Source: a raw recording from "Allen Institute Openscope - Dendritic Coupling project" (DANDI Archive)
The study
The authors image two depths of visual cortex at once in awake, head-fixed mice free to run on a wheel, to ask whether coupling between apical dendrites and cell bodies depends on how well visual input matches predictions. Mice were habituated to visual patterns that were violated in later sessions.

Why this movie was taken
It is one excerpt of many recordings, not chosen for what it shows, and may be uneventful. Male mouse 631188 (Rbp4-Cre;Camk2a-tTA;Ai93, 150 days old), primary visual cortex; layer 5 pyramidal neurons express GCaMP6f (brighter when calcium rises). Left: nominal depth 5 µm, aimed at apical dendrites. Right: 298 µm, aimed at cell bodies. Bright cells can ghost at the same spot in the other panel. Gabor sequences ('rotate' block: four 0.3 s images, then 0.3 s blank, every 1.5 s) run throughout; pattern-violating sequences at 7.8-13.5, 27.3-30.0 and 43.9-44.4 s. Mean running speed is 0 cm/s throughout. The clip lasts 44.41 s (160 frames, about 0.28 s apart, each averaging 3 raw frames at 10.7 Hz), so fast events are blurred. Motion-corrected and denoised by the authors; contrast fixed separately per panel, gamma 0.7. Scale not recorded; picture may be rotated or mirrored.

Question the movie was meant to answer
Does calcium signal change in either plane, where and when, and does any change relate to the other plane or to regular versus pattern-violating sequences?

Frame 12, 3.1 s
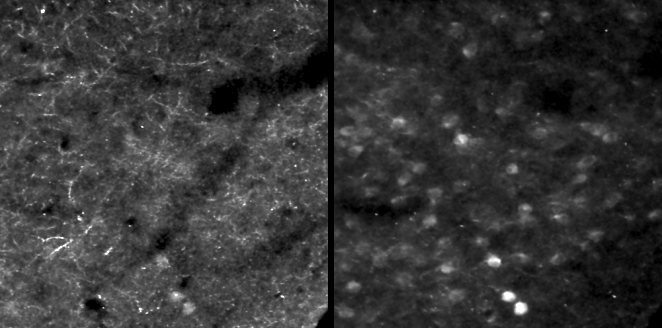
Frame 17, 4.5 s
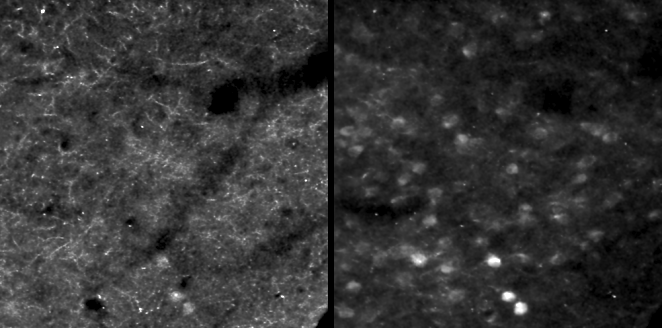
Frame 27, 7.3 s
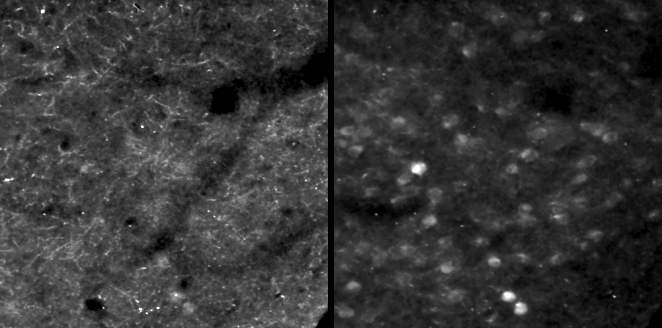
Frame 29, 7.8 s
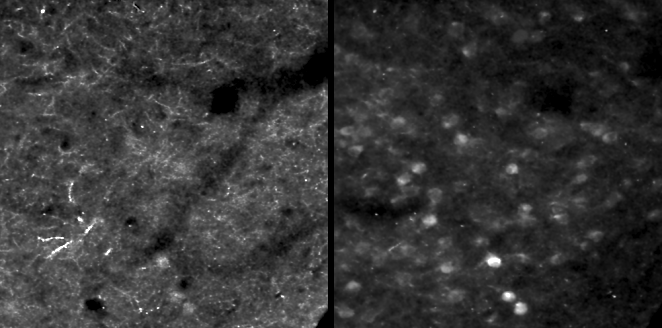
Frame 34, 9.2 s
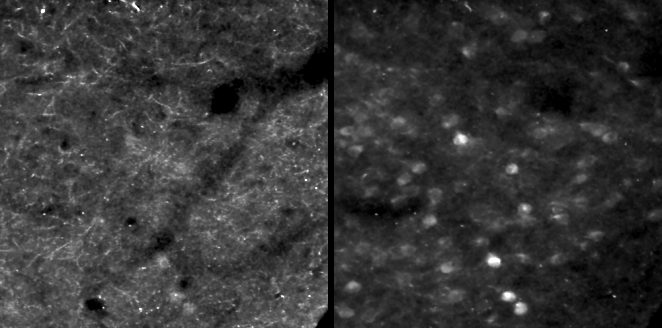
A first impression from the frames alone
All three broad branch flares, and the bursts of both candidate parent somata, start near a sequence boundary. The stated violation times and the 1.5 s period put nominal sequence starts at about 0.3, 1.8, 3.3, ... 7.8, ... 16.8, ... 21.3 s. The branch flares begin at 3.1, 7.8 and 21.5 s, each within about 0.2 s of a start. The two paired somata burst at 1.7-2.0, 3.1 and 7.8 s, and at 16.8-17.0 and 21.5 s, again near starts. The earlier notes compared violation with regular periods but not phase within the sequence. This suggests (inference) that broad tuft calcium is favoured at the blank-to-first-image transition, as an onset response or an anticipatory signal, whether or not the pattern is violated. There are only three branch events, 0.28 s frames cannot order calcium against image onset, and the pattern was found after the fact. Many other somatic bursts (7.3, 10.3, 14.5, 31.3, 43.0 s) fall at other phases.

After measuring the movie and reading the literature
Many deep-layer neurons repeat at their own moment
Three bright branch flares do fall close to the start of an image sequence, but so few events cannot show a general preference for that moment; what the movie does show is that 12 of the 16 cell positions active at least three times kept repeating at their own moment in the sequence, early, middle or late.

First, what is missing: logged image times, full-rate frames and jittered or omitted sequence starts were not available, so cause and sub-0.28 s order are untested. The within-movie blank control was indecisive.

Layer 5 pyramidal cells send dendrites to the cortical surface, and this clip shows three conspicuous flares of such branches. The first reader noticed that all three fall near the start of a 1.5 s image sequence and proposed that tuft calcium is favoured as the blank gives way to the first image.

The flares are real and still images of motion are negligible. Timing is roughly as stated, but two of three begin rising in a frame lying in the blank before image A; only the third starts after A. If the stated times hold to 50 ms, those two are not responses to A (inference). The parent somata are candidates only.

The generalisation is not supported. These are the three largest events; among the next, some are also near a boundary and others are mid- or late-sequence. Concentration falls from 0.75 for three to 0.13 for the top forty. The first 0.3 s does hold an excess, 27 of 72 branch and 50 of 155 soma events, but it is not significant when events in shared frames stay together. The flares represent two cells, chance about 0.12 before post-hoc choice, and 30% locking would be missed about half the time. A weak bias stays open. None of four other Gabor movies shows a boundary preference.

What does hold is narrower and different. Of 16 soma-plane positions with three or more onsets, 12 repeat at their own phase, against 20% after shuffling labels; compact spots alone give 8 of 12. Phases are spread through the sequence, with eight of twelve in the blank or first image. It repeats in two of four other Gabor movies, including a violation-free one, and not in LM or in mouse 621602. Against it: four positions are unlocked, later and within-violation pairs are weaker, and after a blank screen the first 9.9 s of Gabors showed no locking in five pairs. Branch repeats are only suggestive (p 0.065). Averaging three frames blurs onsets but does not create cell-specific phases, since shuffling keeps the same frames; a 44 s excerpt does limit repeats per cell.

The simplest reading is ordinary visual selectivity, since patches keep their places within a session in the predecessor design, where consistent sequence responses are reported. Cells active in the gray between sequences are known in layer 2/3, and partial soma-to-tuft spread is known. No paper on this dataset was found.

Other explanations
(1) General tuft response near sequence starts: not significant, and two of three flares begin before A, which argues against an onset response. About 10%; a weak bias is not excluded.
(2) Response to the end of image D / arrival of the blank (blank starts at -0.3 s): fits S1 and soma (138,126), frames 12, 34, 55 at -0.26, -0.12, -0.26 s. A version of the best explanation for these cells; about 40% for S1.
(3) Anticipation of image A: same timing as (2), not separable here; about 10% for S1.
(4) Chance for the branch flares: 0.12 for two independent cells before selection. Does not explain same-position locking, which survives shuffling of cell labels.
(5) Artefact: motion at most 0.15 px. Ghosts could duplicate some positions (dendrites in the soma plane, e.g. (245,58) and (218,77), share frames 13 and 29), but 8 of 12 compact positions remain locked. Aliasing with 0.28 s frames: phases evenly sampled and label shuffling keeps the same frames.

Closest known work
Nearest: PMC10192216 (opened, passages): same A-B-C-D-gray 300 ms design; somatic and dendritic ROIs respond clearly to Gabor sequences, some selected as consistent across sequences. Differs: one plane at a time; onset in Fig. 9 means the whole stimulus from gray. Left as new here: only counts of same-position locking in this two-plane dataset and two branch/soma examples near the blank.
PMC10860604 (opened, passages): patch positions fixed per image within a session; violation responses averaged over ROIs.
PMC10849505 (opened, passages): layer 2/3 V1, ABCD then 800 ms gray; element-selective cells, some active about 300 ms into gray, others ramping to the end of gray even before training. Same: timing within blank. Differs: layer, stimulus, blank length, no dendrites.
PMC6974354 (opened, passages): V1 layer 5 tuft events almost always shared with soma, about 40% of somatic events fail to reach tuft. Consistent with S1 at 1.7 s and S2 at 16.8 s lacking their strong flare, if they are the parents.
PMC10244179 (title/abstract only): LM feedback engages V1 dendrites; nothing on sequence phase in what was read.

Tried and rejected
Running-baseline detector flooded by slow decline (919 branch 'events'), replaced by frame-to-frame rise detection. Population power at 1.5 s was high but not exceptional (82nd-95th percentile in main). The random-frame null of a check (cosine 0.46) was replaced by label shuffling with separated onsets. In a check branch-plane repeats were only suggestive: 6 positions, cosine 0.38, p 0.065, so locking is not claimed for branches. LM branch plane R 0.29 at 1.00 s, p 0.18. Cannot be run here: logged image times, raw 10.7 Hz frames, the full session, jittered or omitted starts.

